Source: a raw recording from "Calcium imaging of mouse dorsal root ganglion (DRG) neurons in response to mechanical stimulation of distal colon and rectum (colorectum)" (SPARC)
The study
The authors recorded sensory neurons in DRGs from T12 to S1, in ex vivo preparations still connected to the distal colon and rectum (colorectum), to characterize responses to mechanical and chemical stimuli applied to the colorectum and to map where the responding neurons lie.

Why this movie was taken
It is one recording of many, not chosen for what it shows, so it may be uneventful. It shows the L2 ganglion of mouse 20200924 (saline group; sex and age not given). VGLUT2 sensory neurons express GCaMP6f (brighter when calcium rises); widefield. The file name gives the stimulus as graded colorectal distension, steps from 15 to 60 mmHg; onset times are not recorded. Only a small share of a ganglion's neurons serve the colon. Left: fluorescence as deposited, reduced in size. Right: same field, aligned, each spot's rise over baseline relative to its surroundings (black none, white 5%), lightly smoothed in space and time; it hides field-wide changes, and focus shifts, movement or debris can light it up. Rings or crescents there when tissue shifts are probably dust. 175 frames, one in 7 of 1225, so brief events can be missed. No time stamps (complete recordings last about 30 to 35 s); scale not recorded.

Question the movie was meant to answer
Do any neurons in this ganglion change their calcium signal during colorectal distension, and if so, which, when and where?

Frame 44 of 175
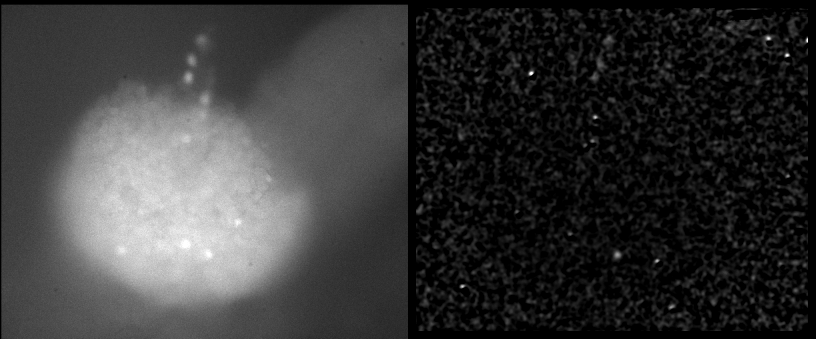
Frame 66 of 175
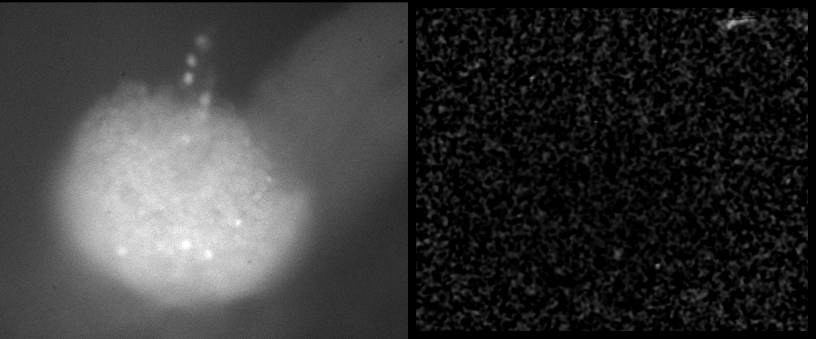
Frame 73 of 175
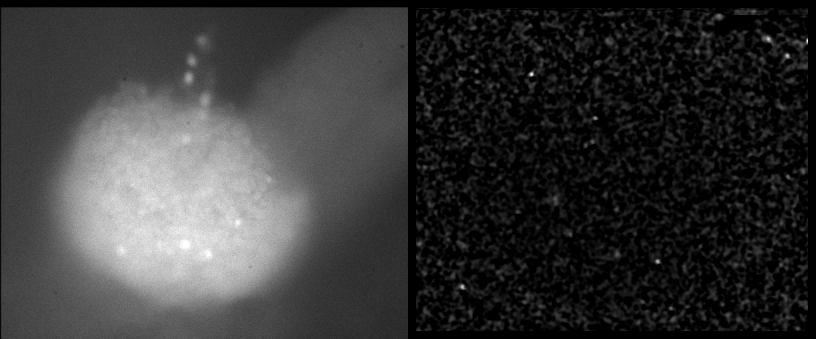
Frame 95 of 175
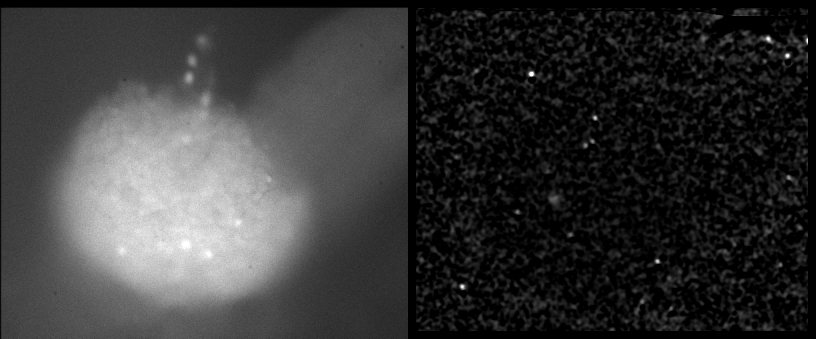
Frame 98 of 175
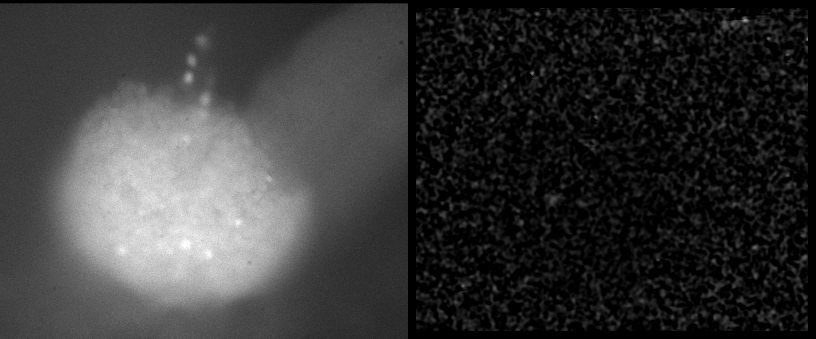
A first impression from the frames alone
One neuron brightens after each of the first three probable pressure releases, most strongly before and through the fourth step. The frames show a soma-sized patch at one fixed place. By the notes it swells by about 1% in frames 33-38, gains about 1-1.5% in frames 66-73, and rises clearly in frames 101-105 to about 3-4%. It does not rise after the fourth release. The three rises begin while the tissue lies still in its returned position, so movement is a poor explanation. Spike conduction from the colon should take far less than the seconds of delay, so a late response would need something slow in the gut. Candidates are recoil or contraction of the wall on deflation, a mediator such as ATP released by stretched epithelium and building up over steps, or after-discharge that grows with repetition. A spontaneous burster that matched the rhythm by chance is as likely from three events, and the missing fourth response counts against a simple off-response.

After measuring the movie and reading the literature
One sensory neuron brightens between gut stretches
In a mouse ganglion still wired to the colon, one blurred, probably deep nerve cell brightened in two of the four periods after a probable stretch was released and stayed bright through the last stretch, but one recording cannot show whether the release drove it.

What cannot be settled comes first: there is one run at this focus, no pressure record and no unstimulated run, so cause is untested. The only repeat of this ganglion, at another focus, shows nothing at this spot.

What is seen is one blurred, soma-sized spot in an L2 ganglion. Tissue displacement gives the clock: four growing blocks at frames 8-31, 40-64, 73-97 and 105-129, matching the paper's four 5-s pressure steps; that these are inflation is inferred. Using only frames after the tissue has returned, the cell rises 1.65% in the second pause and 2.16% in the third. None of 461 other sites in the ganglion does either. The signal is then held near 3% through step 4 and fades over 3-4 s.

The count is therefore two of four releases. The first-pause brightening is a jump that coincides with tissue movement and then declines, so it may be positional; after the fourth release the signal falls. The cell also climbs during step 3. The first reader's "first three releases" is too strong.

Movement is not irrelevant. After correction, changes of 0.6-1.1% still coincide with the first two releases and the onset of step 3, and 0.76% of the final fade coincides with a one-pixel creep. Without correction, step 4 itself adds 0.75% and removes 0.71%. The two larger rises between edges survive with and without correction, with three ring sizes (timing and level) and while neighbouring bright cells stay flat. They are in the unsmoothed left panel, so display processing did not create them; one-in-seven sampling may hide spikes.

Is it tied to release? Upward slope is concentrated in the pauses (circular-shift p 0.011, 0.04 with a fourth window; 0 of 3000 phase-randomised traces), and none of four other active cells shows this significantly. All these tests are post hoc and on one trace. Slow events unrelated to step edges occur in other cells, and lumbar splanchnic nerves fire at rest. I favour irregular or ongoing firing (about 42%) over a release-linked response (about 30%), a sustained high-threshold response (18%) and artefact (10%).

The nearest paper, PMC7991386, uses the same preparation and sorts cells by pressure or shear; the passages read name no release-driven class, though its example traces could not be viewed. Searches found none among colorectal afferents. What is left as new is one cell with two pause-timed rises. Repeating at this focus with randomized pauses, a no-distension run, all raw frames and recorded pressure would decide it.

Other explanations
1. Response tied to pressure release (recoil, contraction, stretch-released mediator), ~30%. For: pauses 2 and 3, timing statistics, onset within about 1 s of release. Against: 2 of 4 releases, signal falls after release 4 (though the cell was already high), growth during step 3, one trial, post hoc, silent Lyr1 site. Mechanism wholly untested.
2. High-threshold distension afferent with sustained discharge, no off-lock, ~18%. For: highest during the largest step, carry-over. Against: nothing in step 2, step-4 onset adds -0.07%, most of the gain precedes it.
3. Movement, focus or dust artefact as the source of the main signal, ~10%. Against: stationary-frame rises, neighbouring bright cells flat, three ring sizes agree. For: several corrected changes coincide with tissue position changes: off1 +1.06% (z 2.9), off2 +0.75% (z 3.5), on3 -0.61% (z -2.5), and -0.76% (z -3.6) at frame 146-147, where the border creeps by one pixel. Without correction step 4 gives +0.75% on and -0.71% off, and release 3 gives -0.72%. So jumps of up to ~1% at edges, including pause 1 and the step-2 dip, may be positional; the 1.7-2.2% rises between edges are not.

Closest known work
Nearest, PMC7991386 (opened, most of it): same preparation, steps and GCaMP line; on-response classes only in the parts read. Left as new: one cell whose rises fall after 2 of 4 releases, cause unknown.
PMC6513768 (opened, excerpts): L5-S1 version, same steps; fluorescence usually returns in 1-2 s and sums at higher firing rates, so the 3-4 s fade suggests continued firing (inference); no off class in the parts read.
PMC4220011 (opened, excerpts): control mouse lumbar splanchnic nerve fires at 1.4 spikes/s at baseline, so ongoing activity is expected; multiunit, nothing on release seen.
PMC6288476 (opened, excerpts): review; muscular afferents also respond to contraction, which makes a recoil drive plausible but not shown.
PMC3791392 (opened, excerpts): ongoing calcium transients during maintained stretch of mouse colon endings, not release.

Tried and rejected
Phase correlation on the left panel gave no step displacement because that panel is already aligned; border height was used.
Lyr1 as a simultaneous second focal plane: rejected, dust at the same pixels (same camera) and step edges differing by up to a frame.
First split of the S1, T12 and L1 panels was wrong, redone.
"Three releases" was narrowed to two after the stationary-frame test. "Movement never matters", in my first draft, was withdrawn after the edge-jump test.
Circular-shift p of 0.0 in a check used a restricted shift set; 0.011 from a check is quoted.
Lyr1's brightest cell also brightens near release 3 (from frame 97, about one frame before the border drops), but it is not significantly pause-concentrated (p 0.24) and bursts again at 160-168.
Processing: the rises are in the left panel, without temporal smoothing, and before and after correction, so alignment, local-contrast display or smoothing did not make them. Keeping 1 frame in 7 cannot invent a multi-frame rise, but it hides spikes, blurs onset by ~0.2 s and could alias faster bursts.

